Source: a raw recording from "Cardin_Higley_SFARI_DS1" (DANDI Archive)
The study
MeCP2 regulates gene expression; its loss causes Rett syndrome and its excess causes MECP2 duplication syndrome. The authors imaged large-scale neocortical activity in awake, head-fixed control, MeCP2 knock-down and MeCP2 overexpression mice.

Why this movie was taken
It is one recording of many, collected to compare the groups, and was not chosen for its content. Female mouse 407, CRISPR MeCP2 overexpression; no stimulus listed. Both hemispheres of dorsal neocortex are seen from above, possibly rotated or mirrored. GCaMP (470 nm excitation) brightens with pooled neural activity; each pixel pools many cells. The authors corrected for blood-flow effects. Left: fluorescence, fixed contrast. Right: dF/F against each pixel's clip mean, smoothed, black -2.5% to white +5.4%; dim, noisy pixels damped. Changes along the midline and rear veins are likely residual blood signal; mottling is noise. Raw rate 10 Hz, 3 raw frames averaged per movie frame (0.3 s); 200 frames, 0 to 59.7 s, excerpted from a longer session. Every 4th line used, enlarged by interpolation; no added motion or bleaching correction. Scale not recorded. Wheel speed averaged 0 cm/s until the last 2 s bin (1 cm/s); the face-movement index ranged 17 to 42 (2 s means).

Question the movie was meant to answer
How does cortical fluorescence vary over space and time in this awake mouse, and does it vary with recorded face or wheel movement?

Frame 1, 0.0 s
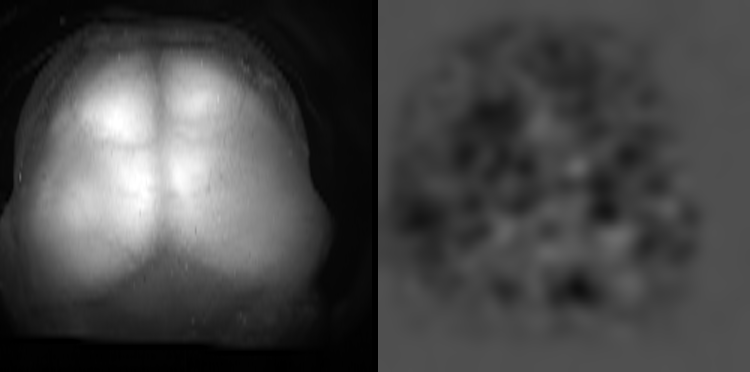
The dorsal neocortex of an awake, head-fixed mouse is close to or slightly below its one-minute average activity, with no coordinated event under way. The dF/F map shows only low-amplitude mottling, mostly noise, with a slight lean below the mean in frontal and lateral cortex and no pattern matched across the hemispheres.

The two hemispheres meet at the midline and diverge toward the rear, so frontal and motor areas probably lie at the narrower end, somatosensory cortex laterally, and retrosplenial and visual cortex behind. Spikes and synaptic input raise calcium in neurons, and GCaMP reports the pooled signal of many cell bodies and neurites, smoothed over hundreds of milliseconds. Raw fluorescence is strongest in medial frontal and parietal cortex and stronger in one hemisphere; this probably reflects indicator expression, illumination and optical clarity rather than firing.

In other awake mice, thalamic and callosal connections help synchronize the hemispheres, while arousal-linked cholinergic and noradrenergic input shifts activity broadly, often with facial movement or locomotion. This mouse overexpresses MeCP2, which could alter excitatory-inhibitory balance, but one animal cannot show that. The wheel is still, so the recording can test whether spontaneous cortical activity follows facial movement without running.

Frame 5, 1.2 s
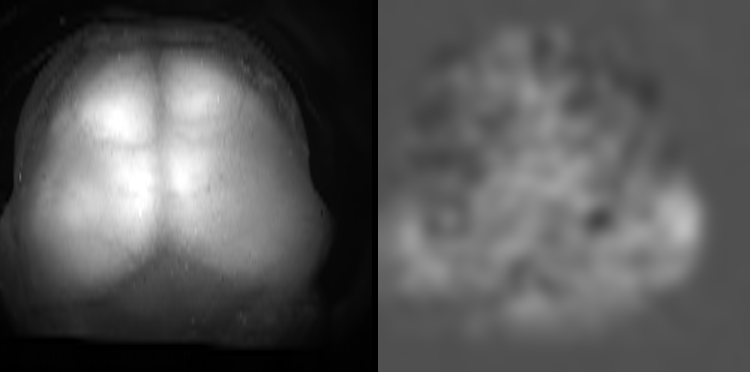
Cortical populations in both hemispheres have become active together, in the first coordinated event of the clip. Up to 0.9 s cortex is at or below its mean, apart from a faint rise in the rear midline wedge; one frame later, at 1.2 s, the dF/F rise covers medial and posterior cortex. It peaks at both posterolateral margins, at about 3% in the hemisphere with dimmer raw fluorescence and 2% in the other. Anterolateral cortex stays near its mean, so the rise is not a uniform brightness change.

The paired lateral patches probably lie in auditory or lateral visual-temporal cortex. A shared thalamic or callosal drive, or an arousal shift, could recruit both sides within about one 0.3 s frame; an unlisted sound is also possible. The wheel is still and the face index averages only 24 for these two seconds, low in its 17 to 42 range, so neither running nor sustained facial movement is needed, though a brief twitch could hide in the average. Sideways tissue shift is far too small to make the lateral peaks. The small parietal low spot, present since the start, is probably a vessel or residual blood signal rather than local silencing.

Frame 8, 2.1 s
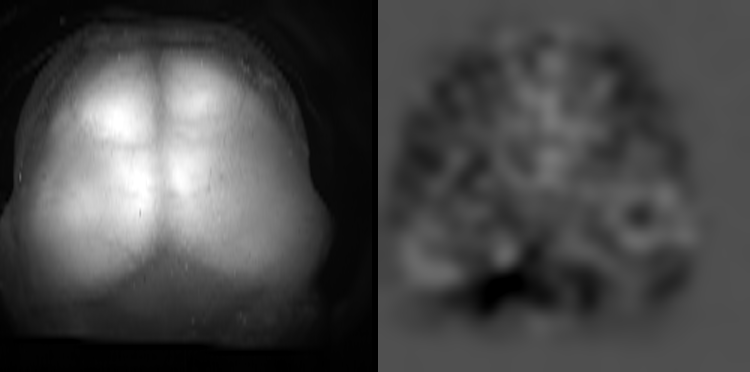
The brief bilateral activation is ending as the recruited cortical populations return toward or below baseline. At 1.5 s the paired posterolateral patches and medial cortex are still raised; by 1.8 s both have weakened, and by 2.1 s frontal and lateral cortex is mostly below its mean. A weak medial rise remains, with a posterolateral remnant now clearer in the hemisphere with brighter raw fluorescence. Shared input has probably ceased, and GCaMP's slow decay would make the signal outlast the spiking.

The deep drop growing along the rear margin from 1.5 s, mainly beside the midline in that same hemisphere, probably comes from blood in the large rear veins. Blood volume often rises about a second after cortical activity and absorbs light, so incomplete correction could leave this trace; movement could too. It should not be read as neuronal silencing.

The parietal low spot I attributed to a vessel faded by 1.5 s, and the one at 2.1 s lies more laterally, so noise or a transient artifact is likelier.

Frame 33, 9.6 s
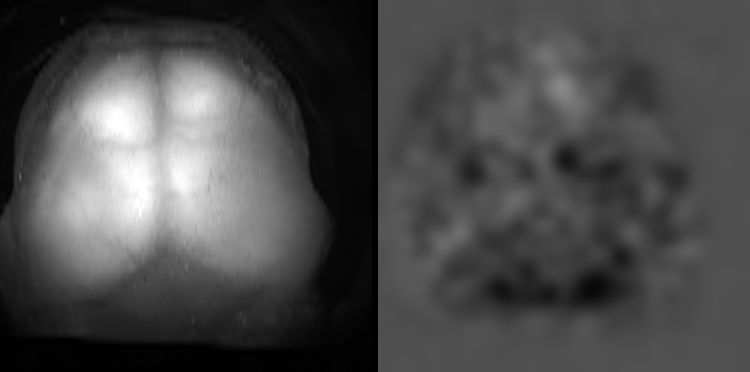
The cortex produces a second shared activation before settling into a quiet state with weak, shifting fluctuations. After the 2.1 s low, populations in both hemispheres rise again within 0.6 s: by 2.7 s central, posterior and dimmer-side lateral cortex is about 1 to 1.5% above its mean, almost as strong overall as at 1.2 s but without dominant lateral peaks. Repeated shared thalamic, callosal or arousal-related drive could recruit both sides twice within 1.5 s. The raised posterior cortex at 3.3 s is its tail. The wheel is still and the face index averages 20 from 2 to 4 s, so sustained facial movement is unlikely to drive it.

Both hemispheres then dip together, deepest at 4.8 s, and are back near their mean by 6.0 s. A weaker, mostly medial rise at 6.3 s lasts one frame; central and frontal cortex is low around 7.8 to 8.4 s, and a small medial frontal rise by 9.6 s is too weak to call a motor event.

The rear-margin drop is deepest at 2.4 s and gone by 3.0 s. It returns at 4.2 to 5.7 s, about two seconds after the second activation, and briefly at 6.6 to 6.9 s and 9.6 s. Delayed blood volume could explain the first return, but the last follows no clear activation, so ongoing vascular fluctuation is also likely.

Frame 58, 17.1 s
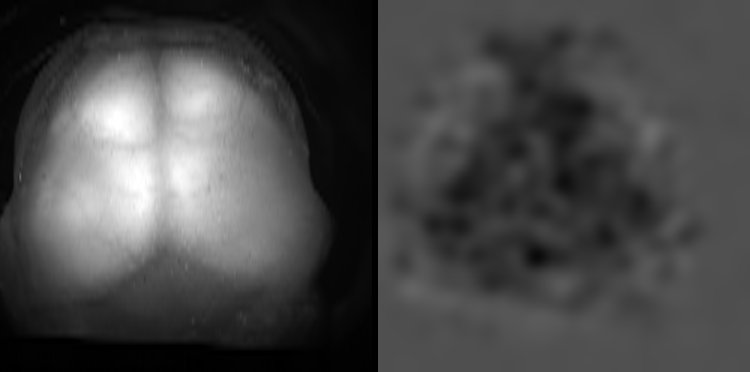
Cortical activity moves through shared rises and lulls in both hemispheres, none as strong as the 1.2 s event. Posterior and lateral cortex rises modestly on both sides at 11.1 to 11.4 s, to about 1.5% at its highest, while the face index averages 31. Both hemispheres then fall together, reaching about 1.1% below their mean at 13.5 s, recover by 14.7 s, and fall again to 1.2% below at 15.3 s. A bilateral fall in synaptic drive or arousal could explain these lulls. However, the frontal midline reaches 2% or more below its mean both times, so residual blood signal in the midline sinus probably deepens them.

At 16.2 s nearly all cortex jumps above its mean for a single frame, strongest in central and posterior medial cortex and shared with the rear wedge. So brief a flash is as likely an artifact as a neural burst. By 17.1 s a different lull spans medial and central cortex, while anterolateral cortex stays near or slightly above its mean. This contrast argues against a uniform brightness loss and may reflect reduced input to medial motor, parietal and retrosplenial populations.

The wheel remains still. The face index drops from 30 to 22 near 14 s, between the two lulls, so a quieter face might accompany the second but not the first.

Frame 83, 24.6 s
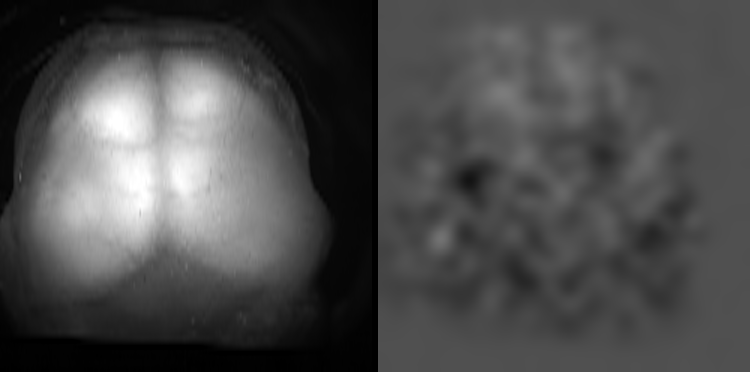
Cortical activity stays mostly below its mean, then nearly all of cortex rises briefly before 24.6 s, leaving only a weak frontal remnant. The 17.1 s lull is short, with posterior cortex back at or just above its mean by 18.3 s. Frontal and medial signal remains low and dips furthest at 21.6 s; posterior and lateral cortex recovers for a single frame at 22.5 s. The frontal midline is about 2% down at 21.6 s and below its mean throughout this stretch, so residual blood signal probably contributes to the frontal trough.

At 24.0 to 24.3 s both hemispheres rise together, including central and lateral as well as frontal cortex. By 24.6 s frontal cortex alone is still slightly raised and posterior cortex is near or below its mean, so this is the fading of a shared rise rather than a frontal activation. Callosal, thalamic or arousal-related input could lift both sides.

The wheel is still. The face index averages 38 from 18 to 20 s and 37 from 22 to 24 s, among its higher values, yet cortex stays at or below its mean in both periods; facial movement at this level therefore does not reliably raise cortical signal.

A low spot in lateral parietal cortex of the brighter hemisphere recurs near the same site at 18.3, 19.5 and 24.6 s, making a fixed vessel plausible rather than local silencing.

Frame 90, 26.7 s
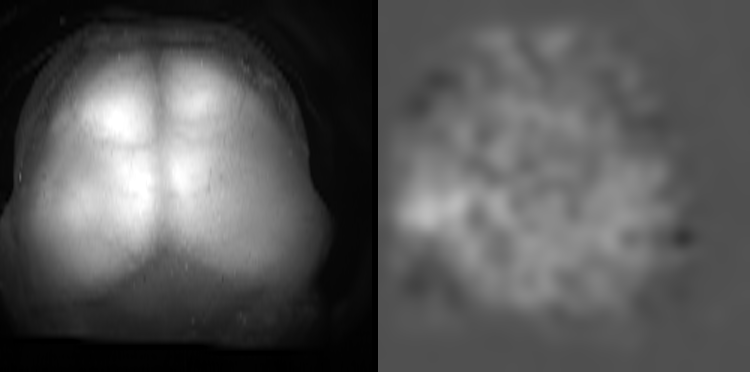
Cortical populations in both hemispheres have become active together again, in the strongest shared rise since 1.2 s. Activity first falls broadly from 24.9 s, lowest at 25.5 s. By 25.8 s posterior cortex and central cortex of the dimmer hemisphere are at or above their mean, while the frontal midline is still low. Medial cortex is modestly raised at 26.1 s, weakens at 26.4 s, and by 26.7 s most medial and posterior cortex rises within one frame.

The sharpest peak is in lateral cortex of the brighter hemisphere, about 3%, where a small patch was already raised at 26.1 and 26.4 s; in the other hemisphere posterior cortex rises clearly but the lateral margin hardly does. Shared thalamic, callosal or arousal-related drive probably recruits both sides, with local input adding to the lateral peak.

The wheel is still, but the face index averages 42 from 26 to 28 s, the highest two seconds of the recording. Facial movement, with the cholinergic and noradrenergic activity that rises at whisker movement in other mice (PMC10238096), is therefore a likely companion of this event, although the 2 s average cannot show which came first.

The parietal low spot of the brighter hemisphere fades by 26.1 s, so any vessel contribution varies.

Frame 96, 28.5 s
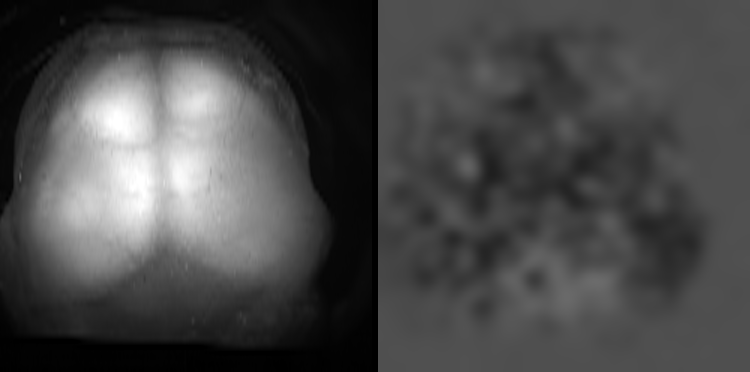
The activation shared by both hemispheres fades over about 1.2 s, and cortical populations then slip into a shallow lull. At 27.0 s the lateral peak in the brighter hemisphere is fading while posterior cortex of the dimmer one stays raised; at 27.3 s cortex is still about 0.6% above its mean, most in posterior and posterior medial areas. Shared drive is probably waning, with GCaMP decay shaping the fall. The face index averages 42 until 28 s and 34 afterwards, so facial movement and cortical signal decline together here.

At 27.6 s the signal rises once more. Its bright midline stripe and rear wedge, near 3%, follow the expected course of the large venous sinuses and mostly fade by 27.9 s, but central and posterior cortex of the dimmer hemisphere also rises away from them. Imperfect blood correction or movement therefore explains the stripe better than a retrosplenial burst, with some neural contribution possible beside it. Its sign is opposite to the rear drop after the 1.2 s event, so the veins show no consistent response to activation.

Lateral and parietal signal falls from 27.9 s, and by 28.5 s both hemispheres are mostly below their mean, except near-mean posterior medial cortex. Reduced synaptic drive or a delayed blood-volume rise could explain this. The wheel remains still.

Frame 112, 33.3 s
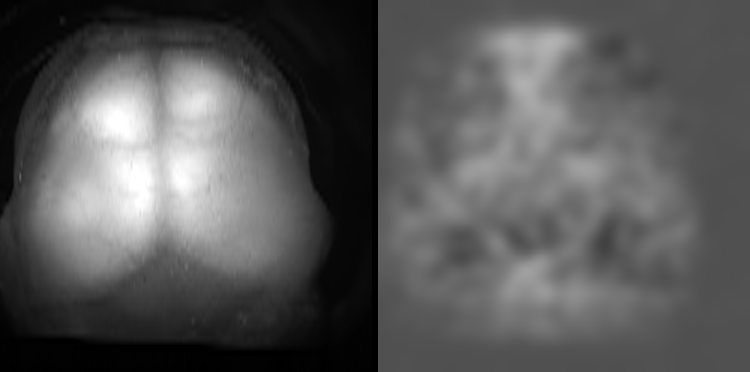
Medial frontal and central cortical populations probably become more active together in both hemispheres by 33.3 s, but part of this rise looks vascular. The lull persists at 29.4 s, deepest at the frontal midline and in posterior medial cortex, and most cortex is near its mean at 30.0 s. At 30.6 to 30.9 s the front margin and rear wedge brighten, joined by the narrow frontal midline, along the expected paths of large veins, while central cortex rises only modestly; by 32.4 s both hemispheres are slightly low again.

From 33.0 s the rise follows the same veins but broadens beyond the midline, and by 33.3 s paired central patches stand nearly 2% above their mean, while paired posterior patches, probably parietal or visual, lag near their mean. Shared callosal, thalamic or arousal-related input to motor and somatosensory cortex could explain this spread. The wheel is still, and the face index eases from 33 to 30 across these seconds, so the rise does not accompany any clear increase in facial movement.

The recurring venous pattern, with no strong activation just before it, supports the blood-or-movement reading of the 27.6 s stripe.

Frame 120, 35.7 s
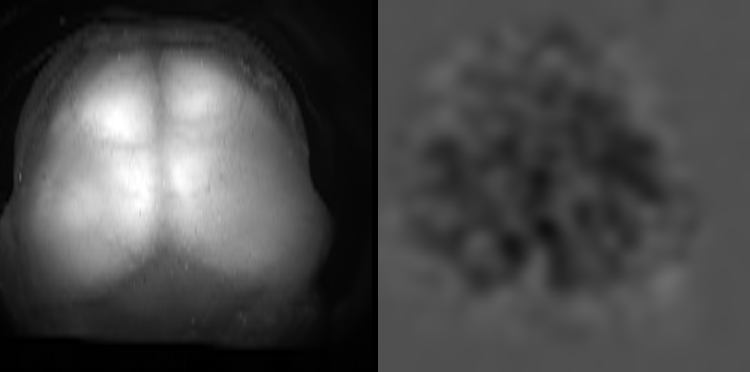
Cortical populations in both hemispheres build up to the largest rise so far and then lose it within about a second. The central rise extends laterally by 33.6 s into paired bands, probably over somatosensory cortex, while posterior medial cortex lags. By 34.2 s nearly all cortex is raised, averaging 1.8% above its mean and about 2% centrally on both sides, and it holds near 1.5% until 34.8 s. The bilateral spread away from the midline supports a neural contribution, probably through shared thalamic or callosal drive.

The frontal midline and rear wedge reach about 3% at the same time, in a venous pattern, so blood or movement adds to the rise. Sideways tissue shift is negligible, leaving blood or movement in depth as the likelier artifact.

Between 34.8 and 35.4 s the signal falls back to its mean on both sides, and by 35.7 s it is about 0.5% below across central, lateral and posterior medial cortex, a moderate lull that is shallower than those at 13.5 and 15.3 s. Withdrawal of synaptic drive, with GCaMP decaying, fits the speed and bilateral extent.

The wheel is still and the face index falls from 30 to 26, so this large rise happens without running and without added facial movement at 2 s resolution.

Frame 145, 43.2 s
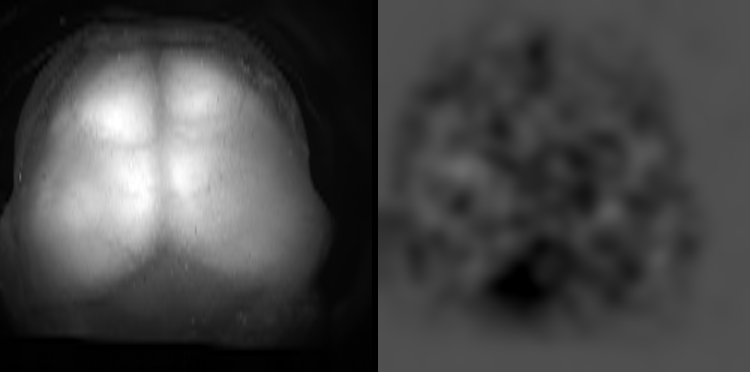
Cortical activity reaches the deepest, broadest trough so far, so the 35.7 s lull was only its beginning. By 36.9 s both hemispheres average about 1.7% below their mean out to the lateral margins, lowest in central cortex and in parietal cortex of the dimmer hemisphere. Withdrawal of shared thalamic or arousal-related drive could produce this, but the sharp drops at the frontal midline and rear margin suggest that blood absorption deepens it.

Recovery comes in two steps. Frontal and lateral cortex climbs most of the way back by 38.4 s, then both hemispheres sink again to about 1.2% below their mean at 39.3 s, with midline and posterior medial cortex lowest. At 39.6 s patches at both posterolateral margins are already back near or above their mean, and within one further frame, by 39.9 s, most cortex is near its mean. Such an abrupt second recovery is too fast for slow venous clearance alone. From 41.1 s activity hovers up to 0.8% below its mean.

The rear margin is about 2% low throughout the trough and drops again at 43.2 s beside the midline in the brighter hemisphere, without a preceding activation, favouring a non-neural origin. The wheel is still. The face index averages 33 during the trough and about 25 during recovery, so a quieter face does not explain the low.

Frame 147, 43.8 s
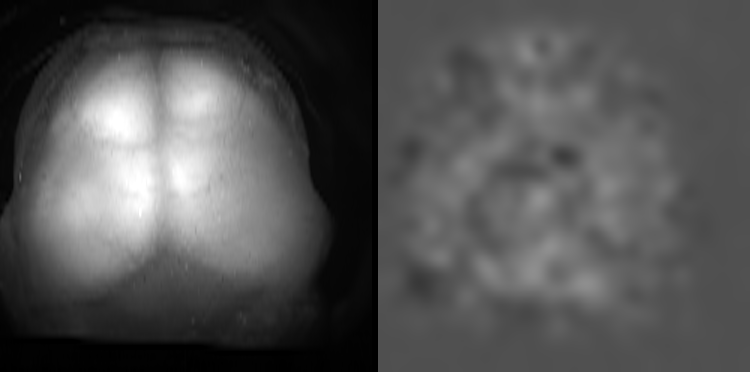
Cortical populations in both hemispheres become more active together, in a modest but broad rise that lacks the strong lateral peaks seen at 1.2 and 26.7 s. At 43.5 s only patches of lateral cortex on both sides are slightly raised while medial cortex stays low; by 43.8 s frontal, central and posterior medial cortex have also risen above their mean within one frame. Shared thalamic, callosal or arousal-related drive could recruit such widespread populations this quickly, with GCaMP's rise time blurring any true lateral-to-medial order. The wheel is still and the face index averages 31, a middling value.

The rear-margin drop halves by 43.5 s and the area is more than 1% above its mean by 43.8 s, reversing together with cortex. Slow clearance of pooled venous blood would probably take longer, so movement in depth or a brief correction error now seems likelier than the venous origin I favoured; sideways tissue shift is negligible. Part of the widespread rise could share that cause. The small low spots beside the midline in central cortex need not be silencing.

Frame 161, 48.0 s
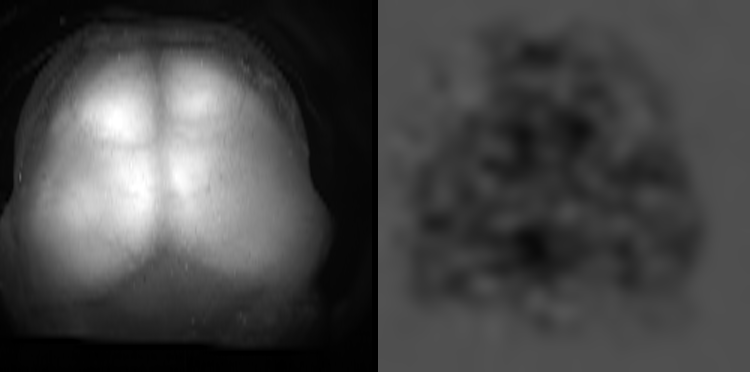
Cortical populations peak in their modest shared activation at 44.1 s, strongest in central cortex of the brighter hemisphere, then lose it and slide into another broad lull. At 44.4 s frontal and central cortex is still raised, as is lateral cortex of the brighter hemisphere; by 44.7 s it has mostly collapsed. Activity flickers around its mean, with a brief rise at 45.6 s, until parietal and lateral cortex, mainly in the brighter hemisphere, falls at 47.4 s; by 48.0 s the lull is bilateral. Reduced shared thalamic or arousal-related drive could explain this, but the low frontal midline and the deepest drop, on the posterior midline, leave room for blood absorption.

The wheel is still. The face index averages 38 from 44 to 46 s and 25 afterwards, so the activation overlaps a period of more facial movement and the lull follows as the face quiets, as arousal-linked input would predict; one such pairing is only suggestive.

The rear margin plunges again at 44.7 s yet is slightly raised by 45.9 s, which favours movement or correction error over slow venous pooling. A sharp low spot at the posterolateral margin of the dimmer hemisphere lasts from 44.1 to 44.7 s and is too circumscribed to read as silencing. The small central low spot beside the midline recurs nearby from 45.3 to 46.5 s, so a fixed vessel is plausible.

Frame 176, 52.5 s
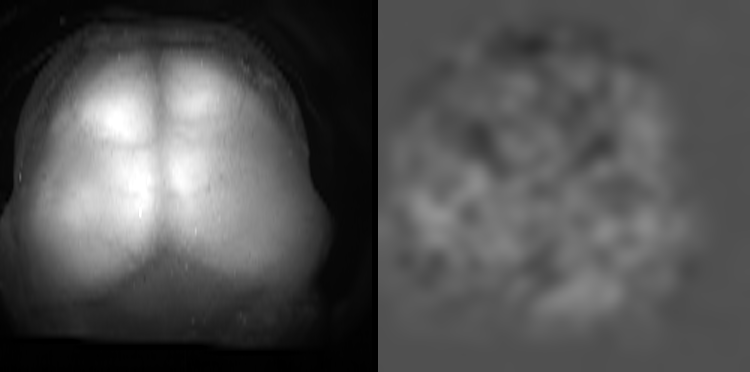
Cortical populations in both hemispheres remain in a shallow, flickering lull for most of this stretch and reach a modest shared rise only at 52.5 s. Lateral cortex partly recovers by 48.6 s, but the average stays about 0.2 to 0.7% below its mean, with medial cortex low again at 49.5 s and central and lateral cortex of the brighter hemisphere at 50.4 s. Most cortex touches its mean for one frame at 51.0 s, and central cortex dips once more at 51.3 to 51.6 s. By 52.5 s parietal and lateral cortex on both sides, probably including somatosensory areas, is raised about 1%, without the strong peaks of 1.2 and 26.7 s.

The wheel is still. The face index averages 21 and then 17, its lowest value in the recording, during the lull, and 29 in the bin where the rise appears. Low arousal with weak thalamic and neuromodulatory drive would fit both, although changes this small could also be residual blood signal.

The frontal margin near the midline stays low from 50.4 s while the rest of cortex rises and falls, so a venous signal is likelier there than silencing. The raised rear margin, now strongest in the dimmer hemisphere, should not be counted as neural activation.

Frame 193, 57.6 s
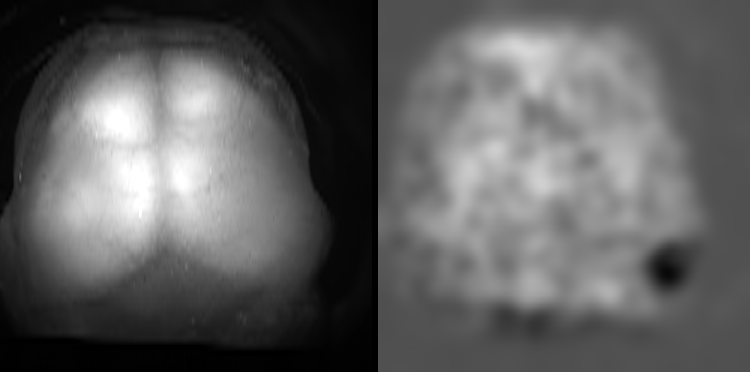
Cortical populations across both hemispheres become active together, matching the broad 34 s rise, after a false start. The 52.5 s rise lapses and returns at 53.4 to 54.0 s in posterior and lateral cortex, then fades, and by 55.8 s both hemispheres are low, deepest along the frontal midline. Frontal and central cortex rises at 56.1 to 56.4 s, falls back to its mean at 57.0 s, and rises again from 57.3 s; by 57.6 s frontal, somatosensory and posterior populations average nearly 2% above their mean. An arousal shift, with cholinergic, noradrenergic and thalamic input, could recruit so much cortex.

The face index climbs from 25 to 40 in the 56 to 58 s bin, one of its highest values, while wheel speed still averages zero. The rise therefore accompanies increased facial movement before any recorded running. In other mice whisker movement also begins seconds before walking (PMC10238096).

The bright frontal midline and low rear margin follow veins, and a sharp low spot at the posterolateral margin of the dimmer hemisphere, clear from 56.4 s, is unlikely to be silencing. It returns at the site of the 44.1 s spot, which suggests a fixed vessel or optical feature, and it lies well behind the 1.2 s lateral peak, so it does not undermine that event.

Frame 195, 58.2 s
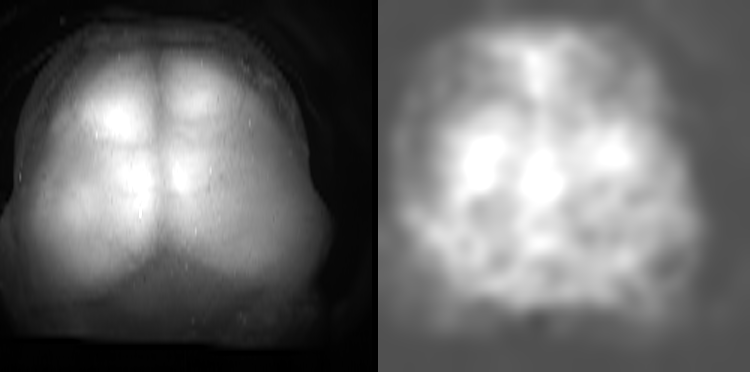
Cortical populations in both hemispheres escalate into the strongest activation so far, averaging about 3.2% above their mean at 58.2 s, so the rise at 57.6 s was only its start. By 57.9 s paired central-lateral patches and medial cortex stand out, larger in the brighter hemisphere; by 58.2 s these condense into two nearly mirror-image foci, each near 6%, and one on the midline, while anterolateral cortex of the brighter hemisphere and the lateral margins rise least. The paired foci probably lie in limb somatosensory or adjoining motor cortex, where motor commands and sensory feedback from limbs or trunk, added to arousal-related drive, could recruit both sides.

The wheel's only recorded movement, averaging 1 cm/s, falls in the bin that begins at 58 s. Cortex was already near 2.8% at 57.9 s with the face index at 40, so cortical activity leads the measured wheel movement in this episode, though slow motion below the rounding could have begun earlier. In other mice activity ramps up across cortex before spontaneous walking (PMC10120783).

The midline focus and frontal stripe may include venous signal, but the paired foci lie away from the midline, favouring neural activity there. A control mouse of the same study shows similar paired foci while it walks. The posterolateral low spot nearly vanishes between 57.9 and 58.2 s, supporting an artifact.

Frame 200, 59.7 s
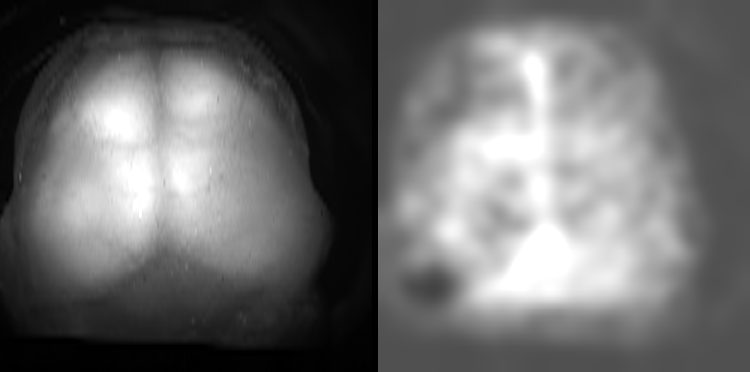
Cortical populations in both hemispheres stay strongly active, about 2.5 to 3.2% above their mean, as the activation moves from sharp foci to a broad, uneven plateau that strengthens again as the clip ends. The paired foci lose roughly a third of their height by 58.5 s, to about 4%, while cortex as a whole falls by only about a seventh, and they then hold steady. A fast GCaMP could decay this quickly once focal drive stops, though a slow variant could not easily; the version is not listed. The frontal midline stripe behaves differently, dropping and rebounding by 58.8 s, so it probably has a separate, vascular source. After the weakest phase at 59.1 s, central and lateral cortex rises from 59.4 s, more strongly in the brighter hemisphere.

The wheel's only recorded movement falls in this bin and the face index stays high at 38, so arousal-related input and limb feedback could sustain the activity.

By 59.7 s the midline stripe and rear wedge outline the large veins, near 6%, and a posterolateral low spot appears in the brighter hemisphere, opposite the earlier one. Vessels that constrict at locomotion onset brighten even activity-insensitive fluorescence in other mice (PMC12119086), so blood clearly may contribute. This single episode links cortex with movement but cannot establish cause.

